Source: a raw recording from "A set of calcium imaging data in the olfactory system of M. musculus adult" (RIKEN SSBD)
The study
In vivo two-photon GCaMP imaging at several levels of the adult mouse olfactory system, comparing activity during nasal airflow (natural breathing, artificial sniffing or continuous flow) and during odors at several dilutions.

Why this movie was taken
It is one trial of a concentration series with acetophenone, guaiacol and blank (no odor) trials. The mouse is living and tracheotomized, with artificial sniffing at one cycle per 0.6 s (inferred). GCaMP3 reports calcium in mitral/tufted cells, probably their dendrites in glomeruli (inferred). The odor is guaiacol 1:300 (inferred from the file label). Onset, about 55 s, is inferred and not recorded; the odor's end is not given. Both panels show the same 477 x 24 µm strip, 0.66 µm per pixel. Top: gray fluorescence, fixed contrast. Bottom: dF/F against the 48-53 s mean: black no change, red +30%, yellow +80%, white +150% or more, blue -25%, cyan -50%. The 211 frames, 0.104 s apart, each average 3 scans and cover 48.0-69.9 s of a 73 s recording. The dF/F panel is blurred by 4 µm; motion, bleaching and detector offset are not corrected. Only a narrow strip is seen.

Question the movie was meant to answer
Does calcium in different parts of the strip change around odor delivery at this dilution, and if so where, when and in which direction?

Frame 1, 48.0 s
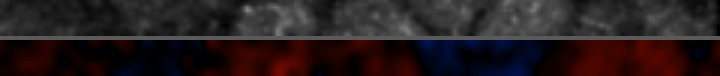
Mitral and tufted cells are the olfactory bulb's output neurons, and the strip probably crosses their dendritic tufts in a row of glomeruli. Several rounded, textured domains about 50 µm or more across, parted by darker gaps, fit this. In the mouse, each glomerulus collects axons from sensory neurons expressing one odorant receptor. Those axons release glutamate onto the tufts, while periglomerular and short-axon cells inhibit both the axon terminals and the tufts. Calcium entering depolarized dendrites brightens GCaMP3, so neighbouring glomeruli can report different receptor inputs, and a fall can mean that ongoing activity has been suppressed.

The bulb is still in its pre-odor state, about 7 s before guaiacol is expected, with air presumably drawn through the nose every 0.6 s. Calcium is not quite uniform: some domains average 5-10% above their baseline mean, with spots up to about 15%, while two adjacent ones sit a few percent below it. Because these small deviations partly follow domain borders, each glomerulus probably fluctuates as a unit, perhaps at its own sniff phase, since airflow alone can drive sensory neurons. One frame cannot separate this from spontaneous activity or slight tissue movement. The experiment asks which glomeruli guaiacol excites or suppresses beyond these fluctuations.

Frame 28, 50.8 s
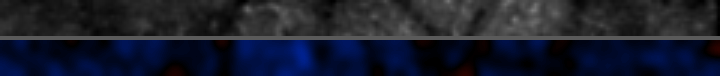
The bulb is still in its pre-odor state, and its output neurons are being driven in a steady rhythm. Calcium in the dim end domain, the ring-textured domain and the far-end domains rises and falls about every 0.6 s, the presumed sniff cycle, by roughly 5-10% either way. The rhythm is glomerulus-specific: the wedge-shaped domain and its neighbours take little part, and the far-end domains peak about 50 ms before the end and ring-textured ones. Shared tissue movement would not easily produce such different sizes and phases, so sniff-paced input from air-sensitive sensory axons is the likelier source. In other work, clean airflow drove responses in about half of glomeruli, differing in strength between them (reviewed in PMC13116878).

Slower drifts ride on this rhythm. The bright domain between ring and wedge stayed slightly high alone around 49.5 s, and the ring-textured domain's troughs reached about 10% below its mean by 50.2 s. Most of the strip is now a few percent low together, but this is one trough of the cycle; most domains were above their means 0.3 s earlier. It is not suppression. A guaiacol response will have to be larger or outlast a sniff.

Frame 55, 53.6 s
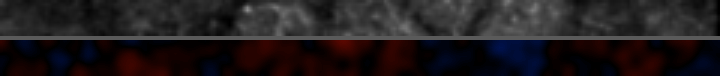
Mitral/tufted calcium keeps its sniff-like rhythm, with no sustained response about 1.4 s before guaiacol is expected. The end and far-end domains rise and fall about every 0.6 s and return to the same mean, so each low or high lasts only part of a cycle: the strip was slightly high at 51.1 s, low at 51.4 s and mixed after that.

The ring-textured domain swings most. It rose to about 13% above its mean at 52.4 s and 10% at 52.9 s, and fell several percent below between and after these peaks, so its earlier low was transient and its input varies from sniff to sniff. The large bright domain beyond the wedge drifted a few percent low from about 52.5 s and is still low while its neighbours are up, so a uniform shift cannot explain everything; its input may be weaker or later, or local inhibition stronger. Domain averages stay within about 14% of baseline, which sets the scale an odor response must exceed.

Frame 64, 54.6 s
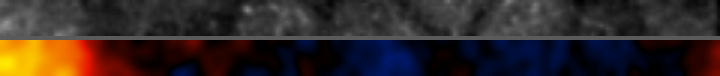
The tufts in the dim domain at one end of the strip are now strongly excited, probably the first guaiacol response. Their calcium was near baseline at 54.4 s, about 25% above it at 54.5 s and is now roughly 60-80% above, far beyond the earlier swings. The rise fills about 60 µm and stops sharply at the domain's border, as expected if one glomerulus's sensory axons began releasing glutamate together onto its mitral/tufted dendrites. Tissue movement is an unlikely cause, because the texture elsewhere stays in place.

This precedes the inferred 55 s onset, so odor probably reached the nose about half a second earlier than assumed; a spontaneous burst is possible until the rise persists or repeats with sniffs. The ring-textured domain's small rise at 54.0-54.2 s, about 12%, has faded. Several other domains are now slightly low, but only within their baseline range, so lateral inhibition cannot be claimed. The extreme opposite edge is just starting to rise, also close to that range.

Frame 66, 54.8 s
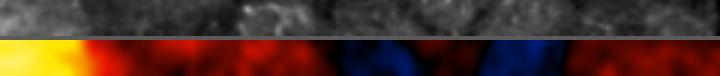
The end glomerulus's mitral/tufted tufts remain strongly excited, and their calcium has nearly stopped climbing: it averages roughly 85% above baseline at 54.7 s and little higher now. Input from the first odor-laden sniff may be easing, although GCaMP3's slow kinetics blur its timing. The raised fringe past its border has widened, possibly from stray fluorescence or neighbouring processes, but the steep step remains, so the strong drive is still confined to one glomerulus.

A weaker rise is now joining elsewhere. The ring-textured domain and the dim tissue beside it have gone from near baseline to about 15-20% above it in 0.2 s, and the far-end domains to about 10%. These could be weaker or later guaiacol responses, but they barely exceed the largest air-paced swings. The two domains flanking the wedge stay about 3-6% low, so the rise is not uniform; a different sniff phase or local inhibition remains equally possible, and neither is shown yet.

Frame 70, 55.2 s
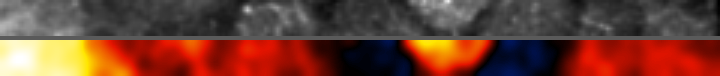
A second glomerulus has now been recruited. Mitral/tufted tufts in the wedge-shaped domain between the two low domains stayed near baseline through 55.0 s, then rose to about 30% in part of the wedge at 55.1 s and to roughly 60-80% now. The tufts themselves brighten without shifting, so movement is unlikely.

The end glomerulus, nearly flat from 54.8 to 55.0 s, climbs again at the same moment, reaching about 150% at its peak. This second step comes about 0.6 s after its first rise, matching the inferred sniff cycle, so both glomeruli are probably driven by the second odor-laden sniff. The wedge's receptor may bind guaiacol less well and need the higher odor level, or its tufts may need summed input.

The ring-textured and far-end domains eased, then rose again to about 30%, strengthening the case for air-paced input. The flanking domains stay slightly low but do not deepen as the wedge fires, so lateral inhibition from it is not evident.

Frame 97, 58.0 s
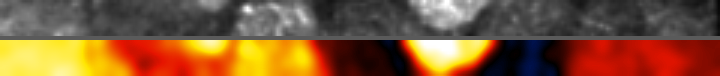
Guaiacol has recruited more glomeruli, and each is now driven sniff by sniff while early and late responders diverge. In the wedge, mitral/tufted calcium climbed past 150% by about 55.9-56.6 s and stays high, though the display limit hides its peak. The ring-textured domain built up over successive sniffs, peaking near 40%, 60% and 77% by 56.6 s, and then swings between about 60% and 85%, so its earlier weak rise now looks like the start of an odor response. A small rounded domain clipped by the strip edge beside it also emerged, passing 100% by 57.1 s. Later sniffs probably built up odor or summed input in these less sensitive glomeruli.

The end glomerulus instead loses a little with each sniff: its average peak fell from about 134% at 55.8-56.4 s to 118% at 57.5 s. Sensory adaptation or inhibition of its axon terminals could do this. In other work, the strongest mitral-cell responses adapted most, while weak ones could even grow (PMC5719977). Bleaching is a poor explanation, because its neighbours held or rose.

The far-end domains respond weakly but steadily, swinging between about 25% and 45% on every sniff. The flanking domains are within a few percent of baseline, so strong lateral suppression is still not seen.

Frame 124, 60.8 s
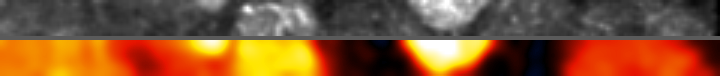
The early-responding end glomerulus keeps losing drive, gradually and sniff by sniff, while the later ones hold or still grow. Its calcium swings by about 30% within each 0.6 s cycle, and from 58.1 to 60.5 s the peaks slid from about 112% to 82% and the troughs from about 85% to 57%. It is now falling into another trough, near 58%. Each sniff still evokes a fresh transient, so odor is still arriving; a steady loss in one glomerulus fits receptor adaptation or inhibition specific to its inputs better than odor ending.

The small clipped domain kept climbing, from about 110% to 140% around 60 s, before easing slightly. The wedge still exceeds 150% in its core with each sniff, and the ring-textured domain swings between about 66% and 87%. The far-end domains rise to 40-48% and fall to about 25% in each cycle, an unchanged weak response. The flanking domains sit at or a few percent above baseline, neither clearly excited nor suppressed.

The domains do not peak together: the end glomerulus leads the wedge and far end by about 0.13 s and the ring by about 0.24 s, although end and ring peaked together in clean air. Guaiacol therefore seems to shift sniff timing as well as response size.

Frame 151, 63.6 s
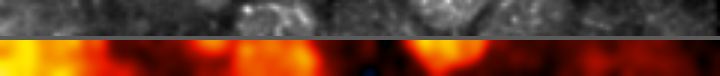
The later-recruited glomeruli are now losing their excitation together, probably because guaiacol delivery has ended and each sniff carries less odor. In the wedge, mitral/tufted calcium dropped from above 150% to about 90% by 61.3 s, then to roughly 60-70%, with small rebounds to about 84%. The small clipped domain fell from about 130% to 50% by 62.9 s. The ring-textured domain held near 75% until 61.3 s, dropped to about 50% by 61.7 s and has hovered around there. The far-end domains' sniff peaks halved within one cycle, from 48% at 60.6 s to 26% at 61.2 s, and their average is now near 10%. Such a drop in several glomeruli within about a second points to one shared cause, odor offset, rather than separate adaptation.

The end glomerulus did not join the drop. Its decline has flattened: it swings between about 50% and 77% on every sniff around a steady mean near 62%. Responding first, it may be the most sensitive, so residual odor could still drive it. Excitation that keeps rising afresh with each sniff outlives GCaMP3 decay and implies continued input. The flanking domains stay slightly above or near baseline, with no large rebound to suggest release from inhibition.

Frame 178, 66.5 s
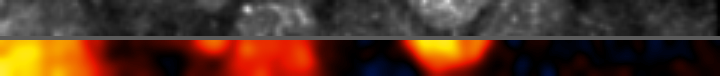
Guaiacol's excitation is dying away unevenly: the weaker responders fade, while the two strongest glomeruli keep receiving drive. In the ring-textured domain, mitral/tufted calcium slid from about 50% to 35% above baseline, and the small clipped domain eased slightly. The far-end domains still swing with each sniff, but their average has fallen almost to baseline, so their weak response has essentially ended.

The end glomerulus cycles regularly, between about 45-50% and 70-75% every 0.6 s, around a mean that slipped only from about 63% to 58%. The wedge does the same between about 46-62% and 65-74%, peaking roughly 0.1 s before the end glomerulus in the latest cycles. GCaMP3 decay alone cannot produce a rise on every sniff, so input continues, probably from residual odor added to the airflow drive; sustained local excitation could add to it. Before odor the wedge hardly followed the sniff, so its persisting rhythm is not simply the earlier air response. Different peak times argue against shared movement. The flanking domains stay within baseline range, so lateral suppression remains unproven.

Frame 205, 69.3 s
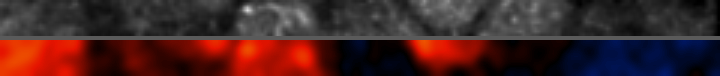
Guaiacol's excitation keeps draining from the responding glomeruli, but about 15 s after the first response none of the strong responders has returned to baseline. In the wedge, mitral/tufted calcium still rebounds with each sniff, but the peaks shrink, from about 69% at 66.5 s to 62%, 48% and 42% by 68.8 s, and the troughs reach about 25% at 69.2 s, so its input is probably weakening. The end glomerulus swings between about 40% and 60-70% in every cycle until 69.0 s and has now sunk to about 32%. It still receives sniff-paced drive, perhaps because it is the most sensitive to residual odor.

The ring-textured domain also cycles, from about 40% at 67.8 s to 14% at 68.3 s and back to roughly 27%; its peaks come near the end glomerulus's troughs. Such opposed swings fit different sniff phases or local circuits better than shared movement, though a small local focus change remains possible. The flanking domain between ring and wedge is only 1-4% low, and the far-end domains cycle around a mean a few percent below baseline. These falls remain within baseline range, so suppression is still unproven.

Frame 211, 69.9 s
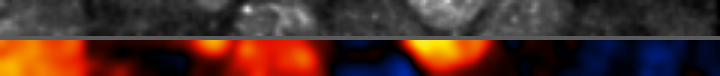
The wedge glomerulus has just received a fresh burst of drive, about 15 s after the first guaiacol response. Calcium in its mitral/tufted tufts averaged about 25-30% above baseline at 69.2-69.3 s, then climbed over 0.4 s to nearly 90%, above 100% in its core, at 69.7 s and is now easing. This is larger than its recent sniff responses and peaks about 0.3 s later than their rhythm predicts. The small clipped domain rose with it, from 30% to nearly 60%, while the ring-textured domain changed little. The end glomerulus, due for its usual sharp peak, climbed only slowly from about 31% to 49%.

Decaying GCaMP3 signal cannot rise like this, so these circuits are still being excited. The altered timing in several glomeruli suggests an unusual sniff carrying residual odor, though spontaneous or lingering network activity is possible. The tufts brighten in place, making sideways movement an unlikely cause.

The far-end domains dipped to about 10-15% below baseline around 69.5 s and partly recovered, and the flanking domains stay near baseline. Overall, guaiacol's clear effect here is selective, staggered, sniff-paced and long-lasting excitation; sustained suppression is not shown.

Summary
Sensory axons expressing one odorant receptor converge on a glomerulus and release glutamate onto mitral/tufted tufts, whose calcium GCaMP3 reports; local interneurons can restrain both partners. The domains here are probably such glomeruli. From 48.0 to about 54.4 s several of them swung 5-10% every 0.6 s, the presumed sniff cycle, while the wedge hardly did. At 54.5 s the end glomerulus fired, then climbed in a second step to about 150% in its core by 55.2 s, one cycle later. The wedge joined at 55.1-55.2 s and passed 150% by 55.9-56.6 s. The ring-textured domain reached about 77% by 56.6 s, the small clipped domain about 140% near 60 s, and the far-end domains swung between 25% and 48%. The end glomerulus sagged smoothly with each sniff, from a mean near 123% to 63%. Most others dropped together from about 61 s, probably as odor ended. Sniff-paced swings continued in the end glomerulus and wedge, with a fresh wedge burst at 69.4-69.7 s. At 69.9 s the strong responders were still above baseline.

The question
The movie answers this largely. Calcium rose strongly in the end, wedge, ring-textured and small clipped domains, and weakly at the far end, while the domains flanking the wedge stayed near baseline. Compare 48.0 with 54.6 and 58.0 s for onset, and 63.6 with 69.9 s for uneven decay. In one blank trial of the same strip none of the strong responses appeared; the largest change was a brief far-end rise to about 20% near 55.7 s. Guaiacol is therefore very likely the cause. Suppression is not shown here: the flank beyond the wedge averaged only about 4% low from 54.8 to 56 s. A similar dip occurs at 1:2700 and 1:8100 but not in the blank, so weak suppression is possible. An acetophenone 1:2700 trial shows a sustained fall of about 10% at the far end, so the method can detect suppression. Timing relative to odor remains uncertain, because the first rise, at 54.5 s, precedes the inferred 55 s onset and comes about 0.8 s earlier than at the lower dilutions.

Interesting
1. The earliest responder was not the strongest: the wedge started about 0.6 s after the end glomerulus, yet exceeded it. At 1:2700 and 1:8100 the end glomerulus instead stayed the stronger, so raising concentration probably recruits the less sensitive wedge. Receptor sensitivity may set latency while input density or local gain sets size. The order is clear, the cause is not. Test with repeated dilutions, sniff-locked averaging and imaging of sensory terminals.

2. The end glomerulus sagged while its neighbours held or grew. It did not sag at the two lower dilutions, where it held near 100%, so bleaching is unlikely and adaptation or presynaptic inhibition that grows with concentration is likely. In other work, stronger mitral-cell responses adapted more (PMC5719977). I am confident of the difference, unsure of the mechanism. Test by imaging terminals and tufts together, with GABA-B receptors blocked, while measuring odor at the nose.

3. Excitation outlasted the peak by more than 8 s and kept rising afresh with sniffs. At the lower dilutions the end glomerulus was back to baseline before 68 s, and the wedge within about 10% of it, which favours odor lingering in the nose after the strong stimulus; network activity is not excluded. The wedge's last burst, from about 25% to nearly 90%, came off the previous rhythm, so an unusual sniff is possible. Test by recording airflow and by stopping it after odor.

